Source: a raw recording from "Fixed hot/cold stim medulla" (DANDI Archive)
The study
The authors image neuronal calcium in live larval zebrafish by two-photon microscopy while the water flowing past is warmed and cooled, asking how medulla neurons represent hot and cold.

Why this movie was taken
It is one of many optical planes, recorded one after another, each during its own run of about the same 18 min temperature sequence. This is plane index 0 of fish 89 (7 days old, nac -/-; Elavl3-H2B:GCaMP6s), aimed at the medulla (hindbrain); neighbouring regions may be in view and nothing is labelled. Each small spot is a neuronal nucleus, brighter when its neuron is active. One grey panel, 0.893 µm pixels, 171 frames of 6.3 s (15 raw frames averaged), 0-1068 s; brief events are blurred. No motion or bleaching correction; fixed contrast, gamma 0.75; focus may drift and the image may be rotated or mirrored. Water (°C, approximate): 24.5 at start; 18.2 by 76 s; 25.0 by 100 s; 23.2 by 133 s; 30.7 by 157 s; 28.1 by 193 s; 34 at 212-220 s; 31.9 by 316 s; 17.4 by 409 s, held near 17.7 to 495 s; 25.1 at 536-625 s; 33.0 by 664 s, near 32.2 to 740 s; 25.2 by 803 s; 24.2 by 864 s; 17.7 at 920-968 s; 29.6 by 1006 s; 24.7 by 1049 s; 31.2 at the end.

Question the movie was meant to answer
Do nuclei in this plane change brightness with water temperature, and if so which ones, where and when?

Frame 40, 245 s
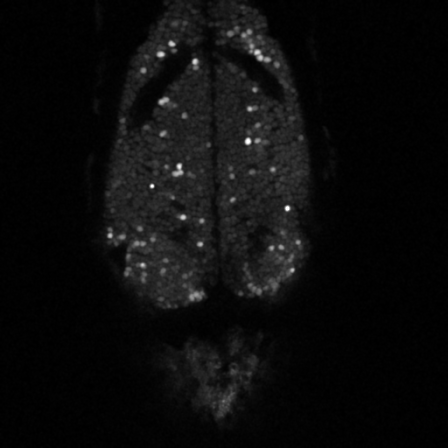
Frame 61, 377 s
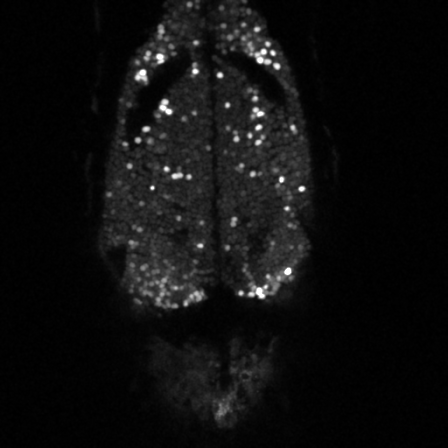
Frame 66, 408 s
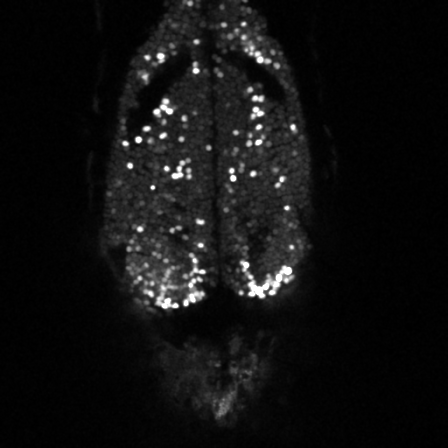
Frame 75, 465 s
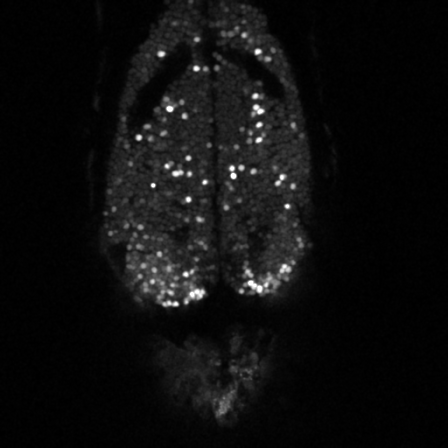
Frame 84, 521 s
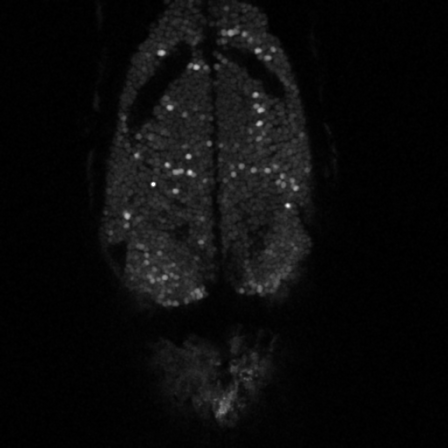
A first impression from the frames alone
Lobe-rim neurons fire massively in one cold period only, although all three reach about the same temperature. The frames show both lobe rims, then a continuous line of inner-edge nuclei, becoming intensely bright at 396-452 s. At 75-88 s and 911-974 s the same rims are only modestly active, at nearly the same water temperature. The middle cold set (columns, medial cluster) is similarly bright in the second and third colds, so gain or focus alone does not explain the difference. The second fall starts near 32 °C and is much larger than the other two. Inference: these neurons read the size of the drop, or recent heat exposure, rather than cold itself. They may be a contrast or thermal-history signal.

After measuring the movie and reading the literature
Rim neurons fire massively in one cold only
In one zebrafish larva, 39 of 84 cold-active neurons in two lobes fired strongly when the water fell from 32 to 17 °C but hardly at all when it fell from about 24 °C to nearly the same cold; whether this edge cluster does so every time is not established.

What could not be shown comes first. There is one large drop per run, always in the same order, and no second recording of this plane. In the two neighbouring planes where the same place could be tested, the edge cluster was not significantly recovered: 5 of 31 against 32 of 229 in plane 4, and 1 of 29 against 29 of 296 in plane 5. So the mass edge event rests on one run of one fish.

Within that run it is real. Three cold periods ended near 18 °C, the first and third starting near 24 °C, the second near 32 °C. In two lobes at the wide end of the plane, 39 of 84 cold-active nuclei fired only in the second, against five only in the first and two only in the third. Their mean rises were 0.07, 0.68 and 0.07, while cold-active medulla cells in the same frames gave 0.37, 0.41 and 0.36. The nuclei are still in view in the third cold (median patch correlation 0.91); the first is less secure (0.78). Display clipping shrinks the contrast, and 6.3 s averaging blurs onset but cannot create a 40 s response absent in the other colds. Frames are not excerpted.

The cells ignite around 405 s, as water nears 18 °C, and fade while it stays cold. They are therefore not thermometers: the third cold spent 56 s at or below 18.2 °C, longer than they had needed, without recruiting them. They look like a bright line on the edges, but a fixed edge criterion does not reach significance, because interior cells are included too.

A broader, weaker pattern supports dependence on history. Second-only cells outnumber third-only cells in all six movies, including two other fish, though in fish 62 this depends on the window and first-only cells are also common. Five right-edge nuclei in plane 4 share the timing, picked after seeing them.

The favoured, untested cause is adaptation: comparing present water with a memory of 60-100 s makes the second fall the strongest. But that fall was also faster and closest to heat, and local one-off recruitment remains a serious rival since the right edge lights up partly in sequence.

No source paper was found. Mouse cortex reads cooling as change (PMC9946826); mouse lamina I cells follow end temperature (PMC8374708). What remains new is a grouped, nearly all-or-none example in larval zebrafish, seen once. Repeating this plane with equal endpoints from 25, 28 and 32 °C, with rate and heat delay varied in random order, would decide it.

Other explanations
Cause is untested for all. The probabilities below overlap with the best explanation.
- Faster cooling (0.156 against 0.113-0.116 °C/s, from the event list): ignition comes only after about 80 s of steady fall, so instantaneous rate is poor; rate with memory cannot be told from drop size. 0.15.
- Gating or fatigue by recent 32-34 °C heat: not separable. 0.15.
- A one-off local recruitment or slow spread in this run: the right inner edge lights in sequence and the mass event was not recovered by place in planes 4 or 5. Against: both lobes rise together, onset against distance is inconsistent (rho -0.11 right, 0.48 left), and the cells and neighbours recover. 0.25.
- Temperature-unrelated arousal event: 0.07.
- Absolute cold or cold duration: 0.03.
- Focus, clipping or processing artefact: 0.05.

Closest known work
- Nearest: PMC9946826 (passages opened), mouse cortex. Cooling responses reflect the magnitude of temperature change, warming absolute temperature. Same: relative coding of cooling. Differs: mammal, cortex, 2 s stimuli; the passages read describe no cluster nearly silent for smaller drops to the same endpoint.
- PMC8374708 (passages opened), mouse lamina I projection neurons. Same: cold responses decay in held cold. Differs: they follow end temperature, not amount of change, which speaks against assuming relative coding in all early pathways.
- PMC5579280 (passages opened), locust chill coma: spreading depolarisation about 1.8 mm/min. Differs: insect, lethal-range cold, neuropil.
- PMC13121368 (passages opened), larval zebrafish CaMPARI2: mainly acoustic; cites preoptic control by deviation from optimal temperature. No cold cluster in the passages.
- PMC10624821 (abstract opening seen in search only), fly thermosensory ON responses track the trajectory of change.
Left as new: the near all-or-none, spatially grouped version in a larval zebrafish hindbrain-area plane, seen once.

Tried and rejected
- Place-matched repeat in planes 4 and 5: negative. Earlier fixed strips gave p=0.018 in plane 4 and 0.35 in plane 5; the plane 4 left strip was 0 of 14.
- Edge against interior within lobes: not significant in any plane.
- Travelling wave from a seed: no consistent relation.
- Global gain: medulla cells flat across colds.
- Unequal windows in checks were replaced by matched ones. With the older windows fish 62 had more third-only than second-only cells (21 against 9), so its bias depends on the window. The matched second window starts at 402 s, chosen around the known peak.
- Naming the lobes: orientation and depth are unlabelled.

